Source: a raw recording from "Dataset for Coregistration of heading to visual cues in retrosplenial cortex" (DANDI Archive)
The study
Awake mice are head-fixed under a two-photon microscope inside an air-floated circular chamber with visual cues on its wall. A motor turns the chamber and the mouse walks along with the floor, so its heading relative to the cues changed while its head stays still. The authors ask how retrosplenial cortex relates the sense of heading to visual landmarks.

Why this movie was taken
It is one of many recordings, from a session in which wall cues were swapped between recordings; the cue set and whether the lights were on are not recorded for this clip. Female mouse SKKS091; excitatory neuron cell bodies and neuropil express GCaMP6s (Slc17a7-Cre), brighter when a neuron fires. One grayscale fluorescence panel, 2.18 µm per pixel, about 830 µm across. 180 frames, about 0.3 s apart, 0 to 53.7 s; each averages 3 raw frames, binned 2x2 and lightly smoothed, so brief events are blurred. Contrast is fixed; motion and bleaching are uncorrected; the view may be rotated or mirrored. The excerpt is raw frames 3708-4247 of 7550. Chamber still 0.0-3.8 s, then turning at about 21 degrees/s from 3.9 s to the end; full turns completed at 21.2 and 38.4 s.

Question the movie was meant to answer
Does the fluorescence of individual cells or neuropil change with chamber rotation or heading, and if so, where and when?

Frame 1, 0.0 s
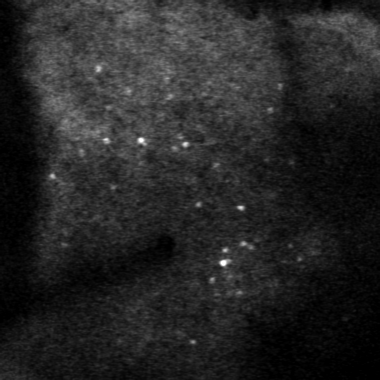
Retrosplenial cortex links the animal's sense of direction to what it sees. From other work, its excitatory neurons receive head-direction signals from the anterior thalamus and landmark signals from visual cortex, and some fire only over a narrow range of headings. Here the mouse's head is fixed, so the semicircular canals report no turn. Once the chamber rotates, any update of heading must come from the moving wall cues, if they are visible, and from the mouse's own steps. Spikes let calcium into a neuron, and GCaMP6s brightens within a few hundred milliseconds and fades over a second or more, so activity will be smeared and slightly late relative to heading.

The chamber is still, so this is the resting state. About two dozen cell bodies stand out, a few of them very bright, while most of the population is lost in the dim haze of neuropil, the mesh of dendrites and axons. That haze is strongest over one side of the field, and the dark bands through it are probably shadows of surface blood vessels. A single frame cannot say whether the bright cells are firing now or simply hold high resting calcium or much indicator; only their changes over time can separate these.

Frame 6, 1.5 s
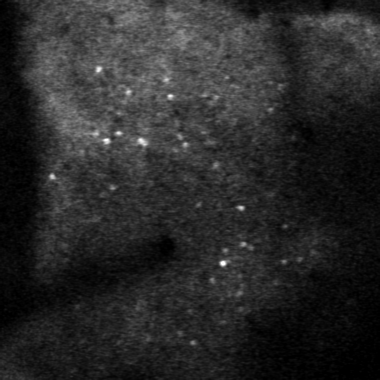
The network is active before the chamber turns: individual neurons switch in and out while heading relative to the cues stays constant. Beside one of the bright cells in the central row, a neuron not distinguishable at the start appears faintly at 0.6 s, is bright by 0.9 s and then slightly dimmer, the fast rise and slower fade expected when a burst of spikes loads GCaMP6s with calcium. Its immediate neighbour brightens too, and a few cells in the brighter neuropil above rise by 1.5 s. Meanwhile another cell in the row dims, probably as calcium is cleared after earlier firing.

The neuropil brightens too, by about a tenth by 1.5 s, more on its bright side than elsewhere, while the tissue hardly moves. Axons and dendrites are therefore probably becoming more active together; the uneven rise and the dimming row cell argue against a simple brightness change. With heading fixed, this activity probably reflects arousal, posture or spontaneous firing. It sets the background that any rotation response must exceed. Some of the earlier bright cells were therefore probably active, while others stay steadily bright and remain ambiguous.

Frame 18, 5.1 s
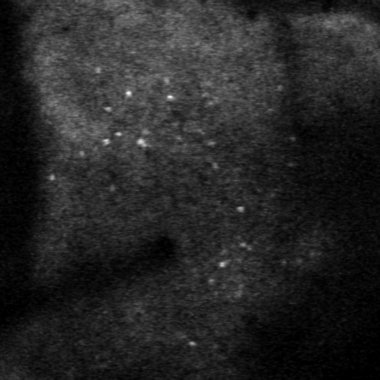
The neuropil is most active before the chamber moves and quietens as turning starts. Its haze peaks near 2.1 s, about a fifth above the start, is still raised at 3.9 s, then falls by roughly a tenth by 5.1 s. The rise cannot be a response to rotation. The fall begins close to turning onset, so it could be suppression by the turn, or simply calcium clearing after a spell of arousal.

Individual neurons change independently. The brightest cell in the upper neuropil fades from 1.5 to 2.7 s, as expected when firing eases and calcium is cleared, while a neighbour brightens by 2.4 s and remains bright. The row's brightest cell loses about half its signal between 1.5 and 4.5 s. Most of these changes precede the turn, so rotation cannot have triggered them.

By 5.1 s, about 25 degrees into the turn, a previously indistinct neuron above the row has appeared within 0.3 s, and the row's brightest cell is recovering, while the cells to its side are weaker. These could reflect the new heading, visual motion or stepping, but similar switching occurred at rest.

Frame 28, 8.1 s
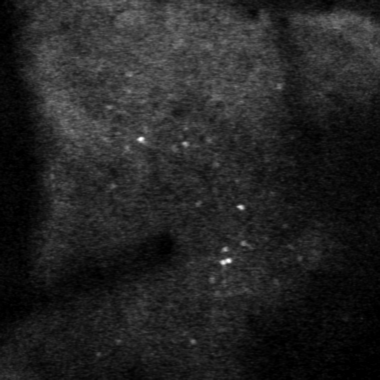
The active set of neurons turns over as the chamber sweeps from about 25 to 88 degrees, while the neuropil goes on quietening, losing nearly another tenth by 6.6 s and then levelling off. Several cells active early in the turn go quiet: two bright neurons in the upper neuropil and those beside the row's brightest cell fade over one to three seconds, the gradual decline expected as calcium clears after firing stops. Others start firing at different times. The row's brightest cell and a neuron between the row and the lower cluster intensify by 5.7 s and stay bright, probably through repeated spiking. A row neuron faint at 6.6 s is clear by 7.2 s, when a lower-cluster cell also rises sharply beside its already bright neighbour.

This staggered handover is what heading-tuned cells would produce, but visual motion, stepping or spontaneous firing could too. Heading tuning predicts that the late pair lights up again near 24.4 s, one turn later. The tissue jumps about 2 µm at 7.2 s, so refocusing could help that pair appear, though it cannot explain the slower opposite changes. The neuropil's fall shows no rotation-driven surge.

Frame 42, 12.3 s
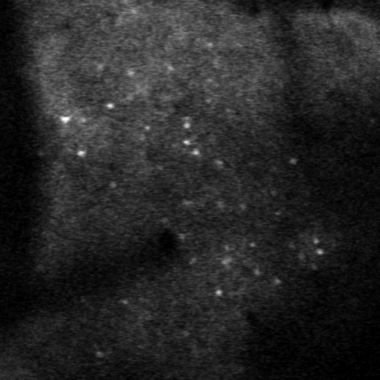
The brain most likely lurches in depth here, so the sharp change of bright neurons late in this interval is probably mostly different cells passing through focus. Until about 10 s the row's brightest cell and the lower pair stay bright, probably through sustained firing, while the neuron between them weakens. From 10.2 s a neuron in the upper neuropil strengthens, and the row's neighbouring bright cell climbs until 11.4 s; with the tissue still quiet, these are better candidates for real firing.

At 11.7 s the whole field blurs, and by 12.0 s it has jumped by about 6 to 7 µm. The row's brightest cell, the neuron below it and the lower pair drop within 0.3 to 0.6 s, faster and more together than GCaMP6s clears. By 12.3 s about a dozen others are sharp, including one at the edge of the neuropil and several in the right-hand cluster, and the neuropil texture has changed. Such axial shifts are common when head-fixed mice move (PMC7318612); a step or posture change could be responsible, though the mouse is not visible. Heading passes from about 145 to 175 degrees, but this turnover cannot test tuning.

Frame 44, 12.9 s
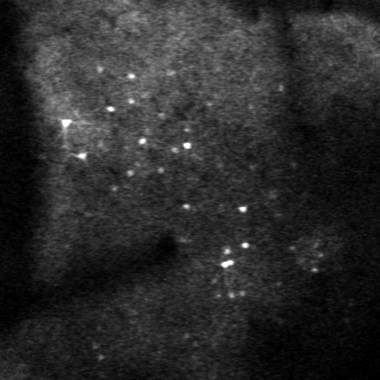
The brain most likely moves back to a stable depth here, so this abrupt swap of bright neurons is probably not a change in firing. By 12.9 s, near a heading of 190 degrees, the earlier core is back and sharply defined: the row's brightest cell, the neuron below it and the lower pair. The pair begins to re-emerge at 12.6 s, but most of the recovery comes in the last 0.3 s. Several cells seen at 12.3 and 12.6 s vanish in that same step, faster than GCaMP6s normally fades. The whole field also shifts, and thin processes, probably dendrites, sharpen on two bright cells at the neuropil edge.

The return is not to the same view: bright neurons at the neuropil edge and in the upper neuropil, inconspicuous before the lurch, remain, so the plane has probably settled slightly displaced, or the movement recruited them. The neuropil is also brightening across the field, by about a tenth over these 0.6 s, which fits a burst of activity accompanying a movement. A step or posture change could have moved the brain, though the mouse is not visible.

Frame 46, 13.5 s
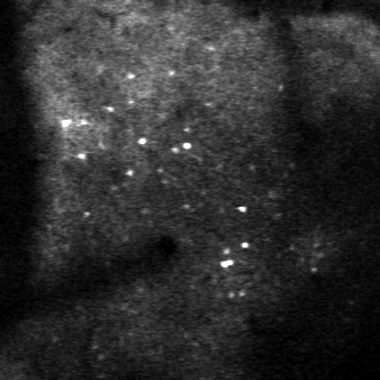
The neuropil surges across the whole field here, peaking at about 13.2 to 13.5 s, roughly 30 percent above its level before the lurch and strongest on its bright side. The tissue has by now almost stopped moving sideways, so a real rise in axonal and dendritic calcium is likely, delayed by GCaMP6s. From other work, movement raises cortical neuronal calcium in mice on an air-lifted platform (PMC10278990); a movement or arousal burst is my guess, and the changed depth could add to it.

The brain probably keeps shifting slightly in depth as the chamber reaches a heading of about 200 degrees. The brightest neuron at the neuropil edge keeps its bright body while its thin process, probably a dendrite, fades by 13.5 s, and a neighbouring cell appears beside it in the same step.

The row's brightest cell and the lower pair stay bright throughout, so they remain in focus and probably hold high calcium. Other neurons change gradually: the row cell's dimmer partner and a cell below the row strengthen, while one above the lower cluster dims between 12.9 and 13.2 s. Some of this could be real firing, but none can yet be tied to heading.

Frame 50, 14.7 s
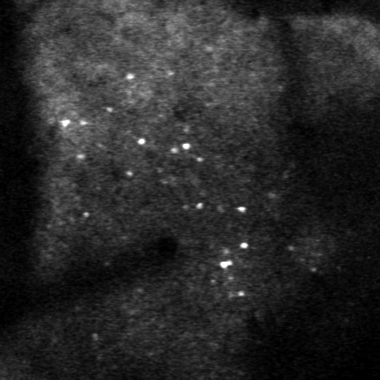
At a heading of about 200 to 225 degrees, the network probably combines new firing in a few neurons with calcium clearance in others, over a steadier core. The best candidate for real firing lies between the row and the lower cluster: it emerges at 14.4 s and is bright by 14.7 s, a rise consistent with a spike burst loading GCaMP6s, while bright neighbours stay sharp. If it is heading-tuned, it should return near 31.8 s.

A second neuron, beside the row's brightest cell, appears from 13.8 s and is bright by 14.4 s. A thin process, possibly its dendrite, already reached that spot at 13.5 s, so its body may instead have drifted into focus.

The neuropil surge subsides by about a tenth over these 1.2 s. Because the tissue holds its sideways position meanwhile, calcium clearance after a brief burst explains this better than refocusing. Several neurons in the upper neuropil and at its edge also dim over about a second, slowly enough for calcium clearance, but the fine processes there fade too, so residual depth drift could contribute.

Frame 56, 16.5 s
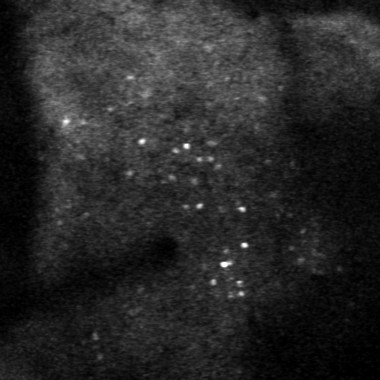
The network hands activity from one group of neurons to another as heading moves from about 225 to 263 degrees, around a steady core. The clearest gain is a neuron just below the central row, absent at 15.0 s but bright by 15.3 s beside an already active neighbour. In the lower cluster, one neuron strengthens from 15.0 s and another appears by 15.3 s, fast rises that suggest spike bursts. If these are heading-tuned, they should return near 32.5 s. Fainter cells beside the row follow later, so recruitment is staggered.

Meanwhile, neurons in the upper neuropil and along its edge dim over one to two seconds, consistent with calcium clearance. The row's brightest cells and the main lower-cluster cells stay sharp and bright, so a large depth shift like the one near 12 s is unlikely. However, losses lie mostly on the neuropil side and gains on the other, so a slight tilt of the tissue could contribute. The neuropil finishes its decline and is back near its usual level by about 15.6 s, so its surge lasted about three seconds and did not track the continuing rotation.

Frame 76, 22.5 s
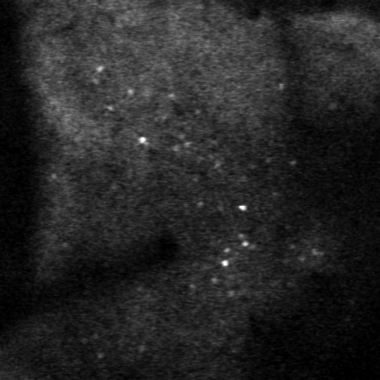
Activity shifts within the row as the chamber completes its first turn, from a heading of about 263 degrees to about 28 degrees of the second. The row's brightest cell dims from 16.5 to 19.8 s, a decline consistent with calcium clearance, then is bright again by 20.4 s and stays so, probably from a new spike burst. Its bright neighbour along the row holds steady to 19.5 s, then fades over two to three seconds. Several row and lower-cluster neurons fade too, while upper-neuropil cells emerge from 19.5 s.

The cleanest burst is in an upper-neuropil neuron that is dark until 19.8 s, jumps at 20.1 s, is brightest from 20.4 to 21.0 s and then fades. It fires near 340 to 355 degrees while the tissue is quiet; heading tuning predicts its return near 37.3-38.2 s. The row cell is active near both 263 and 343 degrees with a dip between, which argues against a single narrow heading field; its rise should recur near 37.6 s.

Three bright cells in and above the lower cluster remain sharp, so a large focus change is unlikely, though the tissue drifts back by about 2 µm. The neuropil shows no clear change as the turn completes.

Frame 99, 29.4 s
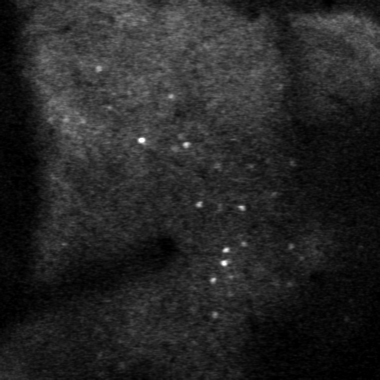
Activity passes from upper-neuropil neurons to the row and lower cluster as heading moves from about 27 to 172 degrees of the second turn. One upper neuron peaks near 23.7 s and dims by 25.8 s. A second fades until it is nearly lost at 29.4 s, a slow decline consistent with calcium clearance, while a third is clearest around 25.8-27.0 s. The row's brightest cell dims at 23.7-24.9 s, then recovers. A neuron below the lower cluster appears by 24.9 s and persists.

The row's other bright neuron is still dim at 27.3 s, then bright by 27.9 s, probably from a spike burst. The tissue twitches by about 3 µm for a single frame at 27.3 s, just beforehand, so a small movement of the mouse could have accompanied its firing; the cell stays bright long after the tissue settles, so refocusing alone is unlikely.

No row neuron clearly brightens near 24.4 s, so the paired return I predicted is not supported. The upper neurons' fading recalls the first turn at similar headings, but one repeat is weak evidence for tuning. Fine processes are briefly clearer at 23.7 s, so a small depth shift may contribute then. The neuropil remains nearly steady, with no broad rotation response.

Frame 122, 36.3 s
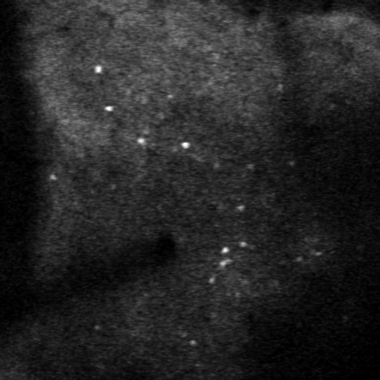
As heading moves from about 172 to 316 degrees of the second turn, upper-neuropil neurons fire in sequence while some row and lower-cluster neurons fall quiet. One upper neuron brightens by 30.6 s, then fades gradually, as calcium clearance predicts. Its neighbour is clearest near 33.0 s and much weaker by 35.1 s. Several of these neurons, with one at the far edge of the neuropil, are ones that were bright before the chamber moved. Their return at quite different headings argues against heading tuning; the neuropil's fine texture also again resembles the start, so a similar plane may partly explain it.

A lone neuron high in the neuropil rises at 33.9 s, peaks at 34.5 s and fades over about two seconds, a typical spike burst. Another appears near 34.8 s and is bright by 36.3 s. The row's second bright neuron dims by 30.6 s and is bright again by 36.3 s.

The returns predicted near 31.8 and 32.5 s are not seen: the neuron between row and lower cluster fades instead, the one below the row stays dark, and the lower cluster dims before partly recovering. Thin processes emerge in the row and lower cluster at 36.3 s, so a slight depth shift may contribute to the latest changes. The neuropil shows no broad rise.

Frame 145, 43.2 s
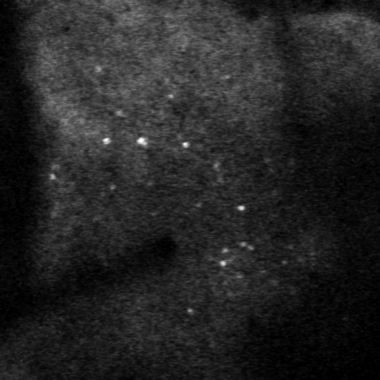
The brain most likely lurches in depth again at 36.6-37.2 s, so the turnover at the start of this interval is mostly a change of focus. Within 0.3 s the tissue jumps about 4 to 5 µm, the row's brightest cell and the lower-cluster cells collapse together, and a few neurons high in the neuropil appear; most of the core is back by 37.5 s. The heading is about 322 degrees, so this lurch came at a different heading from the one near 12 s. The neuropil rises by nearly a tenth until 38.7 s, then drops below its earlier level, and a neuropil-edge neuron with thin processes emerges and fades over several seconds. The row cell's brightening by 37.5 s is therefore recovery of focus and cannot test the predicted return.

After the lurch, two neurons fire clearly. The upper-neuropil neuron that burst at 20.1 s jumps at 38.1 s and fades over about three seconds. That is 18 s later, near 354 degrees against 338, the best repeat so far, though one coincidence among many cells is weak evidence. A neuron between the row and the lower cluster is bright by 38.7 s, then fades until nearly lost at 43.2 s.

Later, a row neuron that was bright before rotation re-emerges by 42.0 s and is bright by 43.2 s, while lower-cluster neurons dim.

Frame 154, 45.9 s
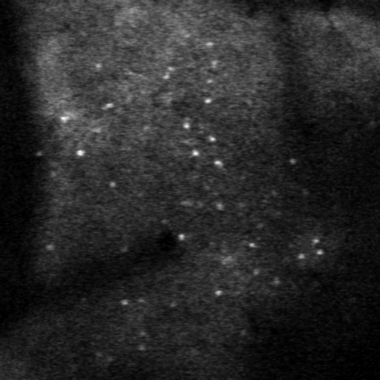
The brain has most likely shifted in depth again, so most of this turnover is different neurons passing through focus rather than activity changing hands. Until 44.7 s the row stays sharp; two of its bright cells lose about half their signal by 45.0 s and are nearly gone by 45.6-45.9 s, when the third and the bright lower-cluster pair follow. That is faster and more concerted than GCaMP6s clearance, and about twenty other neurons appear across the field while the neuropil and vessel texture change. The losses are staggered, probably because the tissue tilts as it moves. The right-hand cluster and a neuropil-edge cell appear, much as near 12 s, suggesting a return to a similar plane. The neuropil is brightening too, by about a tenth by 45.9 s.

The shift begins at a heading of about 139 degrees, fairly close to the lurch near 12 s, but the second turn had none here and instead had one near 322 degrees, so heading is a poor explanation; stepping or posture could be responsible.

Earlier changes are better firing candidates: an upper-neuropil neuron brightens by 43.8 s, and a lower-cluster cell by 44.4 s, while the row is still in focus.

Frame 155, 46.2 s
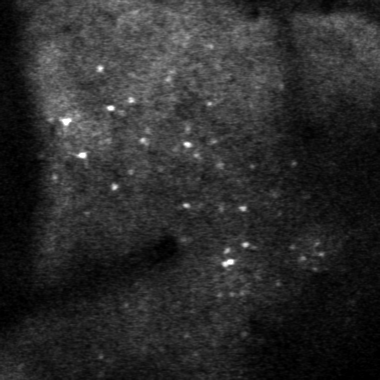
The brain most likely moved back toward its earlier depth, so this second abrupt swap of bright neurons again says little about firing in those cells. In 0.3 s the lower-cluster pair and its upper neighbour, two row neurons and a cell in the middle of the field return together. Meanwhile, several neurons between the upper neuropil and the row, and one beside the vessel shadow, fade sharply or vanish, faster than GCaMP6s normally dims. The tissue also shifts sideways by about 5 µm, the vessel shadow broadens, and a neuropil-edge neuron regains thin processes, probably dendrites, as it did at 12.9 s.

The returning cells were probably still rich in calcium while out of focus. The return is incomplete: the right-hand cluster remains faintly visible. The heading is about 164 degrees, against about 190 at the earlier return, so a brief movement by the mouse, such as a step, remains a likelier cause than heading.

The neuropil keeps brightening and is now about a fifth above its level before the shift, as it was after the lurch near 12 s. A burst of activity accompanying movement would do this; a change of depth could add to it.

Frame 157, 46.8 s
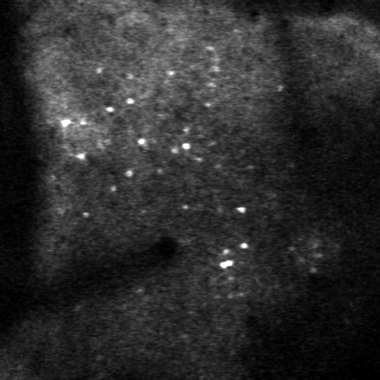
The neuropil reaches its peak here, about a quarter above its level before the lurch, while the brain settles back toward its earlier depth. The surge again follows the movement by about a second, as it did at 13.2-13.5 s, and probably reflects axons and dendrites activated with a movement or arousal, smeared by GCaMP6s.

The bright set keeps changing without much evidence of new firing. The clearest clue is the neuropil-edge neuron: its thin process, probably a dendrite, is distinct at 46.5 s and fainter by 46.8 s, just as a neighbouring cell appears beside it. The same sequence followed the first return, at 12.9 to 13.5 s, which suggests the tissue is retracing a similar path.

Row neurons and one below the row brighten mostly by 46.5 s, and a chain of small upper-neuropil cells emerges at 46.8 s. Spike bursts could raise GCaMP6s this quickly, but the right-hand cluster and several scattered cells fade over the same interval, and the tissue drifts a few micrometres, so refocusing explains the set better. The lower-cluster pair stays bright, probably still rich in calcium. At a heading of about 175 degrees, none of these gains can be assigned to heading.

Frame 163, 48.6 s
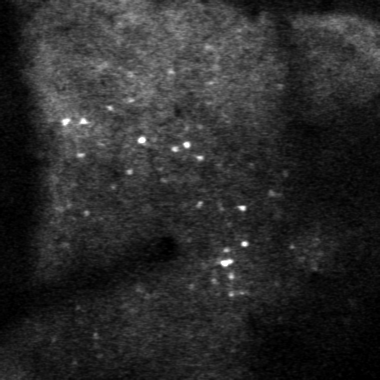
The tissue is probably still settling slowly, with some real calcium decay and new firing mixed in, as heading moves from about 175 to 213 degrees of the third turn. The neuropil begins to fall from its peak, though it is still well above its level before the lurch. Several upper-neuropil neurons and the one below the neuropil edge fade gradually over one to two seconds, a pace that fits calcium clearance. Meanwhile, the partner of the brightest neuropil-edge neuron strengthens steadily to match it, a row neuron brightens by 47.4 s, and a cell between the row and the lower cluster emerges by about 48 s, as does one just below the bright pair.

Upper-neuropil losses with gains nearer the row and lower cluster also followed the first depth return, at 13.5-14.7 s and similar headings. Because the second turn, with no lurch at these headings, did not reproduce the predicted gains, retraced tissue movement, or the same movement-linked activity, explains the resemblance better than heading tuning. A drift of a few micrometres and the fading right-hand cluster support this. The row's brightest cells and lower pair stay sharp.

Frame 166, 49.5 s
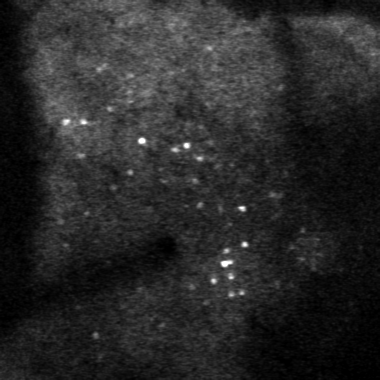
A few lower-cluster neurons probably start firing while upper-neuropil and neuropil-edge neurons quieten, as heading moves from about 213 to 232 degrees of the third turn. Below the bright pair, one neuron strengthens from 48.9 s to 49.5 s and a second becomes distinct beside an already visible neighbour. The bright pair and the row's brightest cell stay sharp, so a large focus shift is unlikely. A faint neuron also appears below the row, but only at 49.5 s. The neuropil-edge pair, the cell beneath it and several upper-neuropil neurons dim over the same interval, and the neuropil itself falls by several percent, a gradual loss consistent with calcium clearance.

Similar gains below the row and in the lower cluster came at 15.0-15.3 s, at nearly the same heading, and one lower-cluster cell is the same in both. That fits heading tuning, but the second turn did not repeat it, and both episodes followed a depth return and a neuropil surge by about 2-3 s. Slow resettling or shared arousal after a movement therefore remains at least as likely.

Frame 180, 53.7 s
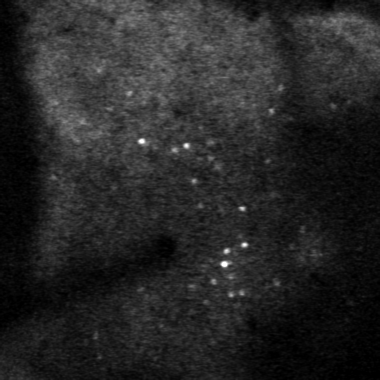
Several neurons fire in staggered bursts while others recover, as heading moves from about 232 to 320 degrees of the third turn. An upper-neuropil neuron emerges by 50.1 s, peaks near 51.0 s and loses half its signal over about two and a half seconds, as expected for a spike burst followed by calcium clearance. Beside the row, one neuron appears by 50.1 s and the next is clearest near 52 s, as their neighbour dims. The neuropil-edge pair fades gradually until nearly lost by 53.7 s, while a cell near the vessel shadow appears late. The neuropil returns to its usual level by about 51.6 s. The row's brightest cell and the main lower-cluster cells stay sharp, making a large focus shift unlikely, though slow drift may contribute.

The same upper-neuropil neuron was bright near a similar heading in the second turn, at 33.0 s, but also at rest and near 23.4 s, so it follows no single heading. Across nearly three turns, individual neurons clearly fluctuate, yet none shows convincing heading tuning. The neuron that burst at 20.1 and 38.1 s is the nearest candidate, and the movie ends before its heading comes round a third time. The neuropil surged after two lurches of the tissue and before the turn, not at a repeated heading.

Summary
Retrosplenial neurons combine head-direction signals from the thalamus with visual landmark signals, as known from other work. With the head fixed, any update of heading here must come from visible cues or stepping. Individual neurons already switched on and off before rotation (0.6-3.8 s), and the neuropil rose by about a fifth by 2.1 s, then fell by a similar amount between 3.9 and 6.6 s as turning began. During the turns, small groups fired in staggered order over a steadier core in the row and lower cluster. The best burst, between the row and the lower cluster, was bright by 38.7 s and nearly lost by 43.2 s. The brain probably shifted in depth three times, at about 11.7-12.9, 36.6-37.2 and 45.0-46.2 s, swapping which neurons were in focus. The first and last were followed by neuropil surges of about 25 to 30 percent, peaking near 13.5 and 46.8 s and fading over about three to five seconds.

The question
The movie answers this partly. Individual neurons change during rotation, but similar changes occurred at rest, so rotation is not shown to cause them. No neuron convincingly followed heading: of about 100 measured cells, none repeated its heading profile well from the first turn to the second, and the returns predicted near 24.4, 31.8 and 32.5 s failed. One upper-neuropil neuron burst at 20.1 and 38.1 s, about one turn apart, but the movie ends before a third test. The neuropil changes broadly, yet at different headings in successive turns, so it appears tied to tissue movement or arousal more than heading. Its fall at turning onset could be a rotation effect. In freely moving mice only about 12 percent of retrosplenial units were head-direction cells (PMC10932540), so under three turns, with depth shifts and unknown lighting, cannot exclude tuning in a few.

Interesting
1. Neuropil surges peaked about a second after the tissue began to lurch, and the first faded while the tissue stayed displaced sideways, so calcium probably rose with a movement; another recording of this field shows the same pairing. A depth effect is the alternative. A mouse video and an activity-independent structural label would test it.

2. Two neurons at the neuropil edge, with thin processes, were bright at 12.9 and 46.2 s but not at 0.0, 22.5 or 53.7 s, and the view settled along a similar path both times. They probably lie at another depth, but could fire with movement. Imaging several planes at once, aligned to movement, would separate these.

3. The row's brightest neuron is bright at many headings, yet fell to about 40 percent near 4.5 and 19.8 s while in focus, so its brightness is at least partly firing. The main lower-cluster cell varies less and could simply hold much indicator. Targeted electrical recording, or a co-expressed calcium-insensitive reference protein, would tell.

